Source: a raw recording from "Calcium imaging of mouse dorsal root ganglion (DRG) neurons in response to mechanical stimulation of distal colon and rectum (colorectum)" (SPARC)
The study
The authors image GCaMP6f in whole mouse dorsal root ganglia (DRG), ex vivo and still connected to the colorectum, to find which sensory neurons respond to mechanical and chemical stimulation of the gut and where they lie.

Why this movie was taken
One of many recordings across ganglia, mice and stimuli, not chosen for its content. T13 ganglion, male, 20 weeks, zymosan group. VGLUT2 neurons express GCaMP6f (brighter when calcium rises); few of a ganglion's neurons serve the colon. Stimulus, from the file name: mucosal shear (fluid flow along the colorectal lining; protocol 20-30 ml/min), onset not recorded. Widefield. Top: fluorescence, reduced in size. Bottom: same field, aligned, each spot's rise over baseline relative to its surroundings (black none, white 4%), lightly smoothed; it hides field-wide changes, and movement, focus shifts or debris can light it up. Rings or crescents during shifts are probably dust. 175 frames, 0 to 34.8 s, one in 12 of 2100 kept, so brief events can be missed. Scale not recorded; the record's pixel size and frame rate don't fit this file.

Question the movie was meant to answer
Do any neurons in this ganglion change calcium during mucosal shear, and if so which, where and when?

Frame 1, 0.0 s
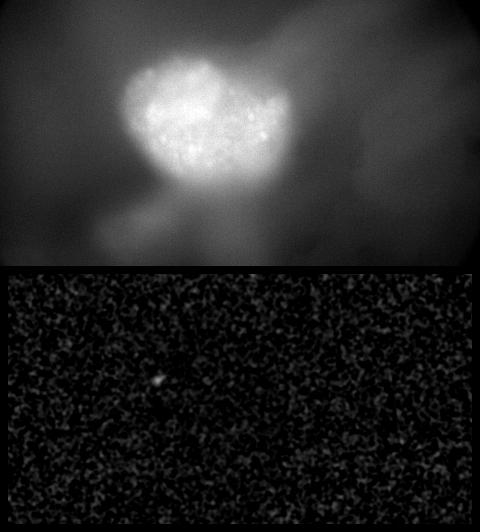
The T13 dorsal root ganglion packs the cell bodies of sensory neurons into a compact mass, with pale, out-of-focus tracts leaving it that are probably its roots and nerve. Each neuron sends one axon branch to the periphery and another to the spinal cord, and only a few here supply the colorectum. When fluid shears the mucosa, mechanically gated channels in colonic endings can depolarise them. The spikes travel to the ganglion and, if they invade the soma, open voltage-gated calcium channels, so GCaMP6f brightens for hundreds of milliseconds or more after a burst. The experiment asks which VGLUT2 neurons do this; zymosan, which is used to provoke colonic inflammation and sensitise afferents, may alter how readily they fire.

Most of the ganglion is quiet relative to its baseline now. Its strong resting glow reflects GCaMP6f content, stacked out-of-focus cells and autofluorescence, so a bright soma is not necessarily an active one. One compact site in the ganglion's brighter lobe, near its edge away from the notch, already sits roughly 2% above baseline. It is probably one neuron with raised calcium, from spontaneous firing or input before recording began, though a small local shift could mimic it. With shear onset unrecorded, it cannot yet be called a shear response.

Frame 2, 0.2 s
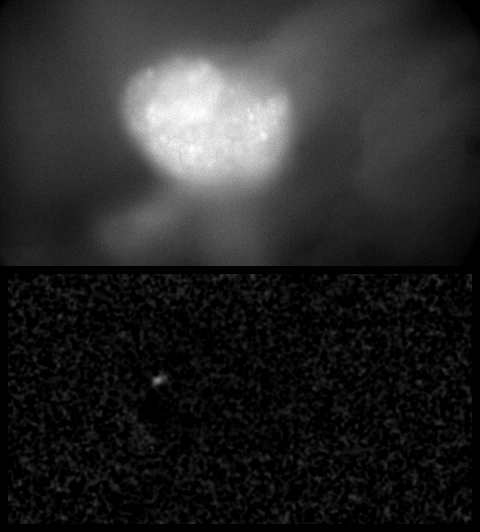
The one candidate neuron in the brighter lobe keeps its signal: the same compact site is still about 2% above baseline, with nearly the same outline and strength. Holding its place across two samples makes random camera noise an unlikely explanation. It does not yet separate calcium from a small local shift, which could also persist.

If it is calcium, 0.2 s is too short to tell a cell still firing from one slowly clearing an earlier load. A soma extrudes and buffers calcium gradually, and GCaMP6f adds its own lag, so a plateau this brief fits either. A clear decline later would favour a finished burst.

No other neuron has joined it. The faint, diffuse patch along the ganglion's margin on the same side is no stronger than background flicker and is not soma-shaped, so I would not count it as a response. There is still no sign of a shear-driven change.

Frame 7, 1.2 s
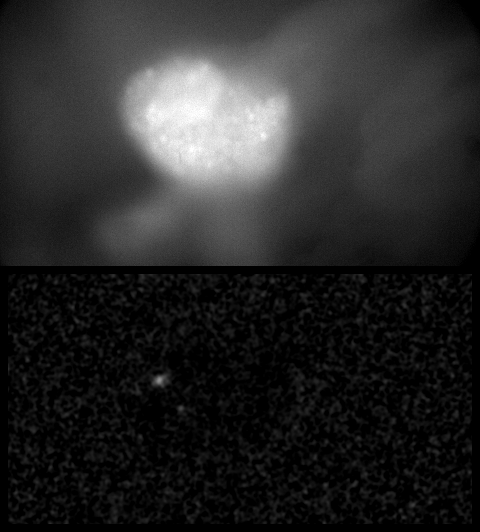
A second neuron may be starting to load calcium. A small, compact site deeper in the ganglion, on the side where the pale tracts emerge, is barely above flicker at 0.6 s, clearer by 0.8 s and still about 1% above baseline at 1.2 s. Its persistence in one place argues against noise. A rise over a few hundred milliseconds fits a few spikes invading a soma, but it is weak enough that a slight focus change on a bright cell could also explain it.

The first neuron remains near 2%, with no decline over the 1.2 s. An isolated brief burst usually decays noticeably in that time with GCaMP6f, so continued firing or slow clearance of a larger load is more likely if this is calcium; a lasting local shift remains possible.

The two sites did not brighten together, and the rest of the ganglion stays quiet. This could be scattered spontaneous activity or early shear recruitment; with onset unknown, neither is favoured. The diffuse marginal patch has faded, supporting its dismissal.

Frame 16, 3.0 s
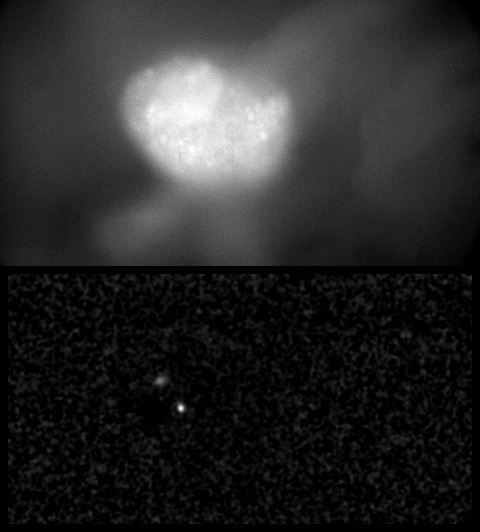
The second neuron now fires what is probably a real burst. Its first weak rise had sunk to just above the flicker by 1.6 s and stayed there through 2.4 s; then the same compact, soma-like site brightened by nearly 4% of its local fluorescence between 2.6 and 2.8 s and neared the top of the scale at 3.0 s. Spikes invading the soma open calcium channels faster than pumps and buffers can clear the load. In lumbosacral ganglia of the same kind of preparation, a single spike usually lifts GCaMP6f by more than 3% and the signal recovers within 1-2 s (PMC6513768), so this step could need only one or a few spikes, and the earlier, smaller rise may have been a weaker discharge. A focus change is unlikely, since neighbouring bright cells did not flash with it. Out-of-focus light dilutes the percentage, so the cell's own change is probably larger.

The first neuron dips slightly near 2 s and is back close to 2% by 3.0 s, so it shows no sustained clearance. The two cells are thus changing independently. No others have joined, so this could be sparse shear recruitment or spontaneous firing.

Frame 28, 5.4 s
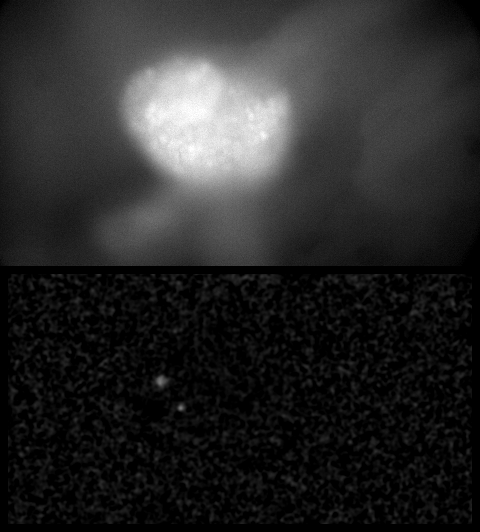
The second neuron is clearing its calcium load. Its signal stays near the 4% ceiling until about 3.8-4.0 s, then falls to roughly 2% by 5.4 s. A jump within a few hundred milliseconds followed by a fall lasting over a second is the asymmetry expected of a calcium transient: spikes open channels quickly, while pumps, mitochondria and buffers remove the load slowly. GCaMP6f in ganglion somata usually recovers within 1-2 s of a spike (PMC6513768), so the soma is probably clearing a larger load, or firing tapered off rather than stopping at once.

At 5.2 s the whole field, ganglion and tracts together, jumps by less than a tenth of a soma's width and stays displaced. The other shear recording of this ganglion jumps the same way at the same moment, so the stimulus protocol probably causes it, and the likeliest cause is the start of flow. If so, the second neuron fired more than 2 s too early for its discharge to be a shear response; spontaneous firing fits better.

The first neuron holds near 2%. A sustained plateau fits continuing low-rate firing, and its signal does not step with the displacement, which argues against movement. No third neuron has joined.

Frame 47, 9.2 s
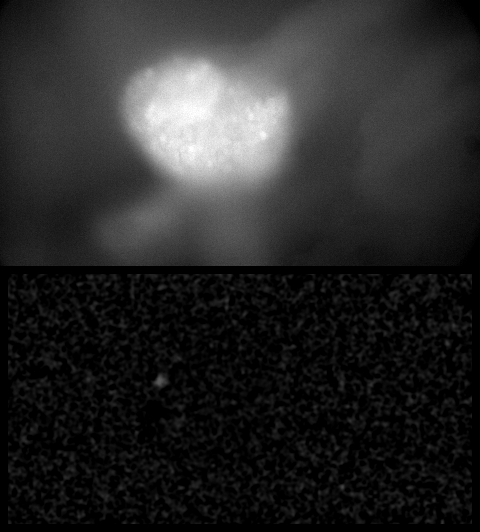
The second neuron has finished clearing its calcium load. Its signal shrinks steadily from about 2% at 5.4 s to barely above flicker by 7.2 s, and it is lost in the flicker from 8.0 s on. The whole transient therefore took about 5 s, with a rise of a few hundred milliseconds and a long, smooth tail. No fresh rise interrupts the fall, so the cell probably fired one discharge and then stopped, or fired too little to reload the soma. If flow did start at 5.2 s, this neuron did not respond to it: it went on recovering through the first seconds of shear.

The first neuron wavers between about 1.5 and 2% and ends near the lower value. Having outlasted its neighbour's entire recovery, it is unlikely to be merely clearing one old load of similar size; continuing low-rate firing fits better. A faint third site farther inside the brighter lobe is only just emerging at 9.0-9.2 s, too recent to judge.

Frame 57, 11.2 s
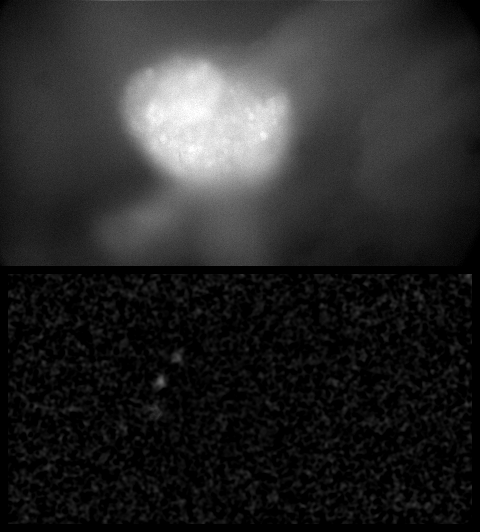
A third neuron, deep or blurred, is probably loading calcium. A soma-sized spot inside the brighter lobe, farther from the ganglion edge than the first neuron, steps up within a few tenths of a second at about 9.0 s, holds near 0.7-0.8%, and edges to about 1% by 11.2 s. A quick step and a plateau suggest a short discharge sustained by sparse further spikes, each adding calcium before the last load is cleared.

A broader patch near the lobe's lower margin switches on at 10.6-10.8 s, going from below its surroundings to nearly 1%. Its blurred outline would suit one or two neurons below the focal plane. Neither change comes with a displacement of the ganglion, and neither site brightened with the larger jump at 5.2 s, so tissue movement is a poor explanation for both.

If flow began at 5.2 s, these two sites rose about 4 and 5 s into it. The third site also rises near 10 s in the other shear recording of this ganglion, which makes a delayed shear response possible, though one repeat could be chance. The first neuron stays near 1.5-2%, still consistent with low-rate firing, and the second stays quiet.

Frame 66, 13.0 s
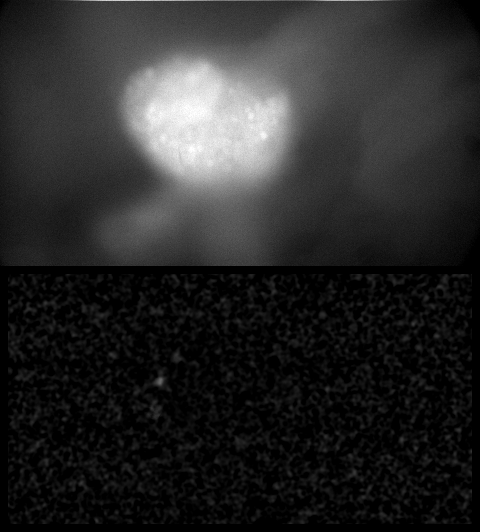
The third neuron keeps its weak calcium signal until about 12.2 s, holding near 1%, and only then begins to lose it, reaching a little over half of that by 13.0 s. A plateau of about three seconds followed by a gradual fall fits sparse spikes that stop, after which pumps and buffers clear the soma.

The patch near the lobe's lower margin stays close to 1% and weakens only slightly. It does not fall with the third site, so the two are behaving as separate sources. The ganglion holds its position and sharpness through this interval, which leaves little for movement or focus to explain; the patch's ragged outline is better read as a cell, or a pair of cells, blurred by depth.

The first neuron stays between about 1.5 and 2%, still fitting low-rate firing. The second shows no new clear burst. The active sites rise and fall on their own schedules, so nothing suggests that several neurons are being recruited together.

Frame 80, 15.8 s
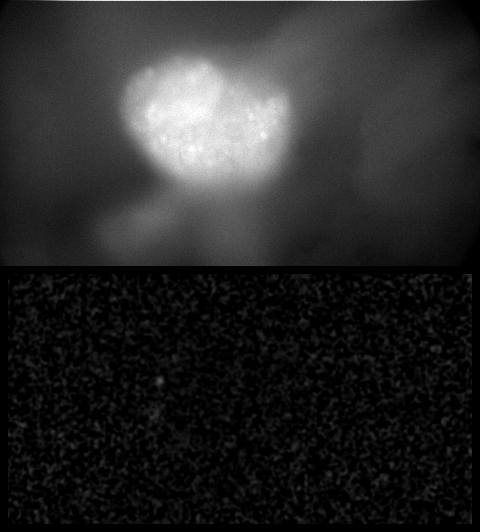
The first neuron's calcium signal is becoming less steady. It holds between about 1.5 and 2% until 13.4 s, drops to about 1% at 14.0 s, partly recovers by 14.8 s and ends near 1-1.5%. A pause in low-rate firing followed by a few new spikes could cause this. The momentary dip at 14.0 s is partly measurement noise, but the lower average that follows is real and fits a slower discharge rate. The ganglion does not shift at that moment, and the site's compact outline at 15.8 s still looks like a soma.

The third site sinks into the flicker by about 14.4 s and stays there to 15.4 s, so its few seconds of calcium entry have been cleared; any flicker at 15.8 s is too weak to count. The patch near the lobe's lower margin persists just under 1% until about 15.4 s and then weakens, consistent with a deep, blurred source that is slow to clear or still firing. The second neuron stays quiet, and no new cell joins, leaving no sign of coordinated recruitment by shear.

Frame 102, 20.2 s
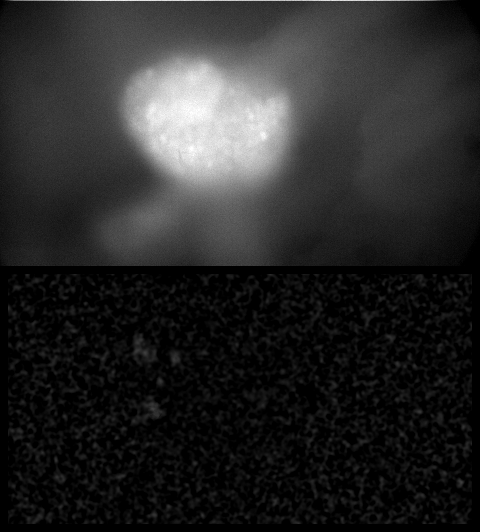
The first neuron no longer holds a steady calcium load. Its signal falls to about half a percent by 16.6 s, returns to roughly 1.5% by 18.2-18.8 s and fades again to under 1% at 20.2 s. Swings lasting one to two seconds fit intermittent firing, because each is long enough for a soma to load and clear. The ganglion creeps by far less than it did in the jump at 5.2 s, and this site did not change clearly with that jump, so movement is the weaker reading.

A ragged patch near the upper outer margin of the brighter lobe emerges at about 18.4 s and grows to just under 1% by 20.2 s. Like the patch at the lower margin, which persists throughout, it lacks a clear soma outline; a deep, blurred neuron starting to load is probable. The two margins did not switch on together, so they need separate sources.

The third site flickers back to about 0.8% at 17.6 s and again at 19.8-20.2 s, possibly a few renewed spikes. The second neuron stays quiet, and these staggered changes do not amount to recruitment at one moment.

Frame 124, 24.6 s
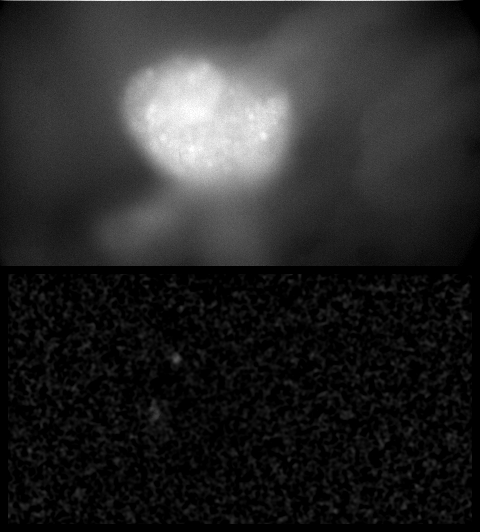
The third neuron is probably accumulating calcium again. The compact site farther inside the brighter lobe climbs from about 0.7% at 20.2 s to a little over 1% by 21.6 s and is still rounded and soma-sized at 24.6 s, when it is about 1.3%. Sparse firing that keeps pace with clearance would fit this rise and plateau, which is longer than its first one.

The first neuron rebounds to about 1% at 20.8-22.4 s, then loses its signal abruptly, within about half a second, at 22.6-23.2 s. This is the end of a load that had been present since the recording began, and it fits a slowly declining discharge that finally stops. The upper marginal patch peaks at 20.6-22.2 s and begins to fade slightly earlier, while the lower patch persists just under 1%. The upper patch had risen while the first neuron was falling, so the two are only loosely in step. Shared afferent input remains possible, but a common movement is not: the ganglion is displaced by almost nothing here.

The second neuron stays quiet. The brief overlap of several weak cells does not establish recruitment.

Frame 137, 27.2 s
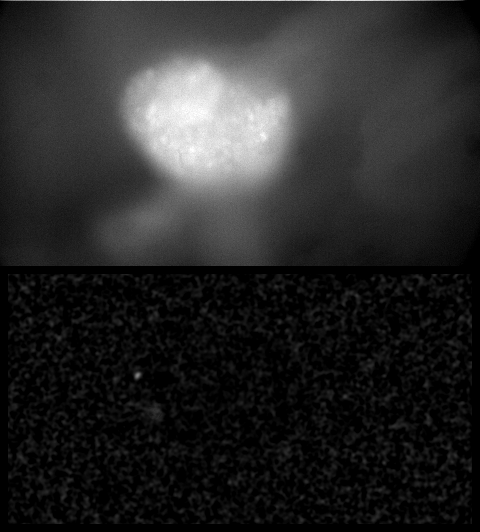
A neuron at the outer edge of the brighter lobe, away from the notch, starts to fire. After a small blip near 26.0 s, a sharp, soma-like site rises from 26.6 s, is clear at 26.8 s and is about 4% above its local background at 27.2 s. That onset resembles the second neuron's and fits spikes invading the soma and opening calcium channels. It is smaller, sharper and closer to the ganglion edge than the first neuron, so it is a different cell.

At 27.2 s the whole field jumps again by less than a tenth of a soma's width, in the direction opposite to the jump at 5.2 s. The other shear recording of this ganglion does the same at the same moment, so this probably marks flow stopping or changing. The edge neuron began about 0.6 s before the jump, so movement did not create it. In that other recording a different neuron also starts firing near 26.2 s, which hints that something in the stimulus just before 27 s drives cells, though two cases are few.

The third site fades from 25.0 s and is almost lost by 26.2 s, as expected if its sparse firing ended. The lower patch stays just under 1%, and the second neuron stays quiet.

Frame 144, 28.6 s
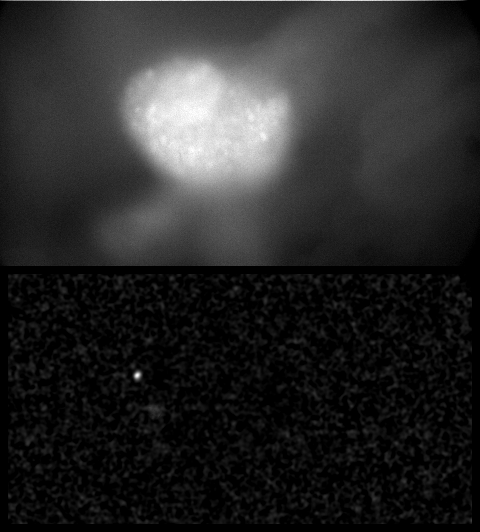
The edge neuron is probably firing repeatedly, with each volley adding calcium to a soma that has not cleared the last. Its signal climbs from a little over 2% at 27.2 s to a first peak around 27.6 s, sags by about 28.2-28.4 s, then jumps to about 4%, the top of the scale, at 28.6 s. A partial fall followed by a quick second rise fits two closely spaced bursts, with pumps and buffers gaining ground between them. The second neuron, by contrast, made one large rise and then only fell.

The compact site stays in place and keeps its rounded outline while the rest of the lobe does not brighten with it. After the jump at 27.2 s the ganglion only creeps, so displacement cannot explain a sag and a second, larger rise.

The lower patch remains diffuse just under 1%, and the second and third neurons stay quiet. If the jump at 27.2 s marks the end of flow, the larger burst comes after it, as an after-discharge or a response to flow stopping; spontaneous firing remains open.

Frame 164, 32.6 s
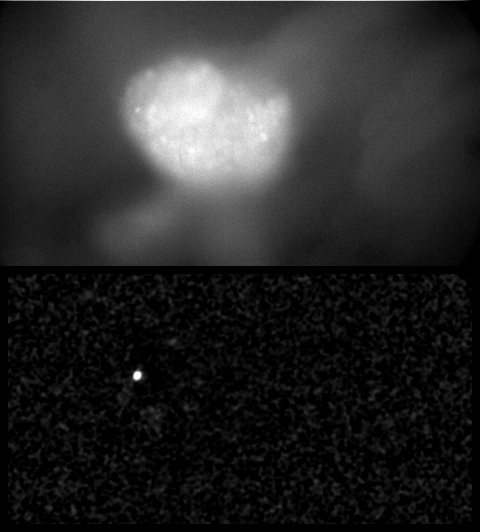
The edge neuron is now probably firing in a sustained train, with calcium entering its soma at least as fast as pumps and buffers remove it. Its signal reaches the 4% ceiling by 28.8-29.2 s, eases near 29.6 s, then grows again from 30.4 s and stays saturated through 32.6 s. The unprocessed fluorescence, which has no such ceiling, shows separate steps: the soma stands about 12% above its immediate surroundings at 29.0 s, sags to about 9% near 29.6 s and reaches roughly 17-18% after 31 s. Repeated volleys that summate before they can be cleared would build such a staircase. The soma now stands out as a bright point in the raw image too, while nearby bright cells do not brighten with it.

The second neuron had risen and cleared within about 5 s; this cell is still climbing or at its plateau after 6 s. An after-discharge following flow, slowly adapting input, ongoing spontaneous firing or sensitised excitability would all do this.

A faint spot in the upper part of the same lobe grows from about 31.2 s and holds near 0.8% from 32.0 s, probably a deeper neuron starting to load weakly. The lower patch remains diffuse, and no other neuron clearly joins.

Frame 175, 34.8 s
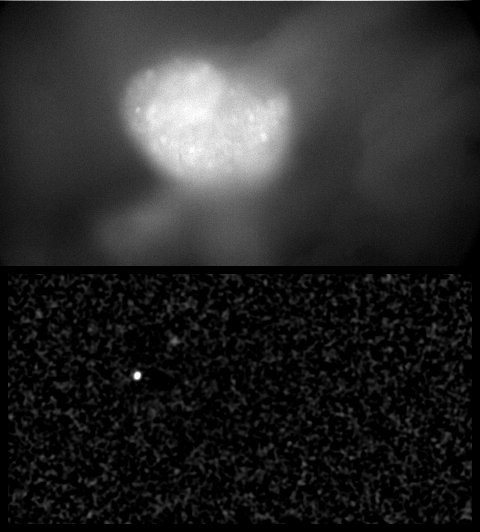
The edge neuron has begun to clear its calcium load as the recording ends, about 8 s after it started to rise. On the 4% scale its soma looks saturated almost to the end, but the unprocessed fluorescence peaks near 18% above its immediate surroundings at 33.4-33.8 s and falls to about 14% by 34.8 s, and the saturated area shrinks with it. Entry has therefore fallen behind pumps and buffers, so firing has probably slowed or stopped. Most of the load is still there, and the end of the recovery lies beyond the recording.

The faint spot in the upper part of the lobe keeps growing slowly and ends a little over 1%. A spot in the same place also grows late in the other shear recording of this ganglion, so weak firing in a deeper, blurred neuron is likelier than chance movement. The lower patch dims.

Overall, the second neuron's single transient near 3 s and the edge neuron's stepped discharge from about 26.6 s are the strongest calcium events. If the two small jumps of the field at 5.2 and 27.2 s mark flow starting and stopping, the first came before shear, and the second began as shear was ending.

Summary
Each sensory neuron in this T13 ganglion has an axon reaching peripheral tissue and the spinal cord. When an ending is depolarised, spikes travel inward. If they invade the soma, voltage-gated channels admit calcium and GCaMP6f brightens until pumps and buffers clear it. Most of the ganglion showed no clear local change throughout.

Two neurons gave strong transients. The second, on the side where the pale tracts emerge, jumped at 2.8 s, peaked near 4% on the map (about 7% unprocessed), fell to about 2% by 5.4 s and was lost in flicker by 8.0 s, as expected of one discharge followed by clearance. The edge neuron, at the brighter lobe's outer margin, began at about 26.6 s, sagged, rose again from 28.6 s in steps to about 18% above its surroundings, and started to decline after 33.8 s.

Weaker sites changed too: the first, present from the start and lost at about 23 s; the third, which switched on at 9.0 s and again near 20-25 s; two blurred marginal patches; and a late spot. Their changes exceed those of quiet parts of the ganglion and do not follow its displacement, so most are probably deeper neurons.

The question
The movie answers this partly. At least two neurons changed calcium: the second from 2.8 to about 7 s (3.0 and 5.4 s show its peak and decay), and the edge neuron from 26.6 s to the end (27.2 and 34.8 s show its onset and its large load). The third and first sites and the patches probably did too.

Flow onset is not recorded, but the whole field jumps slightly at 5.2 s and back at 27.2 s. The other shear recording of this ganglion jumps at the same two moments, and the distension recordings examined do not show this pair, so these probably mark flow starting and stopping. On that reading the second neuron fired before shear and is not a shear response. The third site and lower patch rose 4-5 s into flow, and the third site also rose near 10 s in the other shear recording; they are possible but weak responders. The edge neuron started just before the second jump and fired mainly after it, so it may follow the end of flow or be spontaneous. No neuron can be firmly assigned to shear. Sampling could miss brief events, the map hides field-wide changes, and absolute times are uncertain because the recorded frame rate does not fit this file.

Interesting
1. The edge neuron fired around the end of the probable flow period, and in the other shear recording a different neuron began near 26.2 s. Some afferents may respond to flow slowing, or discharge late. I am confident of the timing, not its cause. Repeated flow steps with a recorded flow trace would test it.

2. The edge neuron was silent during a distension recording in the same layer, whereas the second neuron's site brightened by about 7% there. In lumbosacral ganglia, mucosal afferents respond to shear but not distension, and muscular ones respond to distension alone (PMC6513768). The edge neuron could be mucosal and the second muscular, but the second also fired before flow, and the edge neuron was not seen firing in the other shear recording, made in a different layer. Repeats of both stimuli at one focus, and a tracer from the colon, would decide.

3. The edge neuron loaded in steps and held calcium for 8 s, while the second cleared in about 5 s. In such somata GCaMP6f usually recovers within 1-2 s of a spike (PMC6513768), so both probably received more than one. Bursting might reflect zymosan sensitisation; that is a guess. Full-rate traces and saline controls would test it.

